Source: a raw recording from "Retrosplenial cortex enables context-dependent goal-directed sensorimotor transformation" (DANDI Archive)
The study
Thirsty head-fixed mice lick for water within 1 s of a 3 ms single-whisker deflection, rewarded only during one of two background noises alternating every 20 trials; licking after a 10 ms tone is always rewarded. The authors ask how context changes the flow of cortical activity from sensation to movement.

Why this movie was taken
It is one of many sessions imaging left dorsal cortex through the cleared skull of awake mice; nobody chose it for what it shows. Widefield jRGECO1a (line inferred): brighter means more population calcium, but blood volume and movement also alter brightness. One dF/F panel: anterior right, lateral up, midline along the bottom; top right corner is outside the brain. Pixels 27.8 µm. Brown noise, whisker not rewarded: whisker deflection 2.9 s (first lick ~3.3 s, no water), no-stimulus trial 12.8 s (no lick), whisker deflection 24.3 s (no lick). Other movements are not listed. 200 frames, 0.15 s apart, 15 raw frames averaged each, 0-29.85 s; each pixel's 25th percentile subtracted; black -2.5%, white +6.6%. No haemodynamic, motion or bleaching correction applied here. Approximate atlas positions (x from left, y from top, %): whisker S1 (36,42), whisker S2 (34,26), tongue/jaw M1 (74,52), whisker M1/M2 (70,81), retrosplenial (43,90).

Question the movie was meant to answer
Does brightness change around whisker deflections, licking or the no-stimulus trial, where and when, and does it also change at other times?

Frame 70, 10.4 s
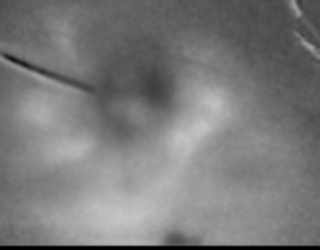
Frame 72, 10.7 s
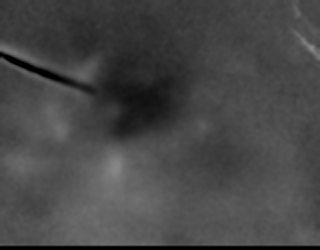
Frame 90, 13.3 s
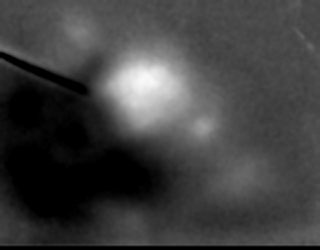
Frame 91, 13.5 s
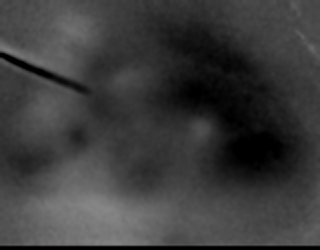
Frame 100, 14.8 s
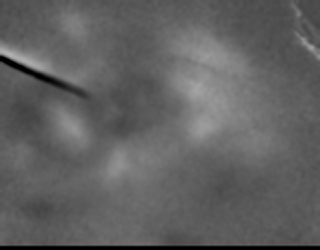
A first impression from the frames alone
Posterior cortex switches off and on in alternate frames for three cycles. Seen: posterior territory is far below baseline at 13.3, 13.7 and 14.0 s, and mostly recovered at 13.5, 13.8 and 14.1 s, while the nearby vessel barely moves. Calculation: with 0.15 s averaged frames, strict alternation fits a rhythm near 3.3 Hz, or an alias near 10 Hz. A steady 5 Hz rhythm should repeat about every 0.6 s and be cut to roughly a third by the averaging. The known ~5 Hz visual/retrosplenial bouts (PMC12894671) therefore match only loosely. This trough also takes in somatosensory cortex, and whisker S1 stays dark through one recovery. Inference: rhythmic withdrawal of shared excitatory drive. The swings are steep for jRGECO1a (half decay about 0.4 s, PMC4846379), so an optical part is possible.

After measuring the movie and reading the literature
Back of mouse cortex dims and recovers rhythmically
Once, for about a second, visual and retrosplenial cortex at the back of one awake mouse's brain dimmed and recovered together about three times a second, probably a short bout of the slow visual-cortex rhythm already known in mice.

Mouse visual cortex can fall into short bouts of low-frequency activity, in which whole populations are silenced and re-excited several times a second. Voltage imaging found roughly half-second, 5 Hz bouts in visual cortex with matching ones in retrosplenial cortex. This movie contains one event that resembles them, in calcium: one bout, in one of six movies.

The observation holds. Posterior cortex drops at 12.9 s, slightly earlier than first noted, with troughs at frames 87, 90, 92 and 94 and recoveries between. Swings exceed 4% dF/F and three troughs are partly clipped. Alternation power is three times any other moment in that region, and the event survives correction for searching eleven regions and all times (run p=0.012). The patch covers visual, retrosplenial and medial parietal/trunk cortex. Whisker S1 does not join: it is bright in one trough, then stays dark.

Could optics or processing produce it? Probably not. The vessel holds its position through the bout wherever measurable and shifts only afterwards. The tdTomato clip, with almost no posterior clipping, shows no such swings. Averaging cannot create alternation from a steady signal, but it could fold a 10 Hz rhythm down to 3.3 Hz. That would need true swings near ±10%, and steady 10 Hz misses the full trough pattern.

The pattern fits about 2.7-3.6 Hz, best near 2.9, and excludes a steady 5 Hz. That is slower than the nearest published bouts and borders on delta. The worry that jRGECO1a is too slow rests on viral expression; in this Thy1 line half-decay is about 150 ms.

Repetition is weak. Mouse PB176 shows abrupt dips in the same territory, mostly single and not significant after correction, and its whisker cortex alternates more strongly still. A third mouse has one weak dip. The same mouse's other session, PB177 and the control have none. Irregular OFF periods are therefore a serious rival, although randomly timed dips give the observed spacing in under 6% of simulations. I could not show that stillness predicts these events.

The most likely account is a bout of the known visual-cortex rhythm, at about 60%. Arousal state and mechanism are untested; dimming cannot separate lost excitation from inhibition. Keyword searches of the source paper found no mention of such bouts, and widefield calcium had already been used to measure 3-6 Hz power. What is new is only a slower, wider single example. Whole-session 100 Hz spectra with face video would settle it.

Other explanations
1. Irregular OFF periods or delta-like down states of posterior cortex in quiet or drowsy waking: about 30%. For: rate near 2.9 Hz, unequal first interval, and PB176's mostly single dips. Against: simulated random 0.1 s dips at 2-4/s give the 2-2 trough spacing in only 1.4-5.6% of epochs, and the corrected surrogate test. This grades into the best explanation.
2. Alias of ~10 Hz: about 4%. A steady 10 Hz gives the last three troughs but never the whole 3-2-2 pattern, and averaging keeps 0.21, so true swings would be near ±10%. A non-steady 10 Hz burst is not excluded.
3. Blood, heartbeat, motion or light: about 4%. Heartbeat should be continuous and appear in the tdTomato clip (visual median 0.06, peak 0.21); vessel static and edge nearly flat. One control clip, another animal, no reflectance.
4. Epileptiform events of transgenic lines: about 2%; published ones are large bright events, mostly anterolateral.

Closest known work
Nearest: PMC12894671 (White et al. 2026, opened). Voltage imaging; spontaneous and evoked ~5 Hz bouts in V1, with co-occurring RSC bouts (RSC map shown for evoked ones), spontaneous rate 0.025/s, median about 0.5 s; none notable in barrel or motor cortex. Same: brief V1+RSC bout without a whisker-cortex rhythm here. Differs: calcium, about 3 Hz, includes medial parietal/trunk cortex.
PMC7758730 (Jacobs et al. 2020, opened): 3-6 Hz widefield GCaMP power, global, higher before Miss trials; shows calcium can follow the band. Differs: power statistics, global.
PMC8018737 (opened): familiar-stimulus 5 Hz V1 oscillation; cites Einstein 2017 for 3-5 Hz V1 oscillations.
PMC5444194 (Einstein 2017) and PMC8815448 (Nestvogel & McCormick 2022): could not be opened, known only through citations.
PMC5604087 (opened): epileptiform events, different sign and place. PMC6181368 (opened): indicator kinetics.
Left as new: only one calcium example, slower and wider than the nearest paper's bouts.

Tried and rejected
Measurements against my reading: PB176 does not pass the corrected test; PB176's strongest alternation is in whisker S1 (1.71, frame 162), and its S1 correlates +0.55 with visual cortex in bouts, so posterior specificity holds only for the main bout; a 4-5 Hz steady rhythm does not fit.
Stillness: not supported as a rule. The high-pass motion index was slightly higher in the main bout than elsewhere (0.092 vs 0.082) and correlated weakly positively with alternation (0.31 main); edge motion -0.19 to 0.43 across four movies. 10 of 11 sharp dips fell in frames not flagged as moving (61-91% of frames are so), and mean alternation was still>moving in 3 of 5 jRGECO1a movies. Suggestive at most.
Locking to the no-stimulus trial at 12.8 s: onset follows by about 0.1 s; n=1. PB176's dips cluster away from listed events except frame 163, so treated as coincidence, not excluded.
Edge phase-correlation gave 5-pixel jumps in dim frames, so it was unreliable; vessel position was used instead.
Processing: 15-frame averaging with 0.15 s sampling can alias 10 Hz and hide 5-7 Hz; black clipping hides trough depth; the 25th-percentile baseline shifts levels but cannot create alternation; the 30 s excerpt prevents an occurrence rate.

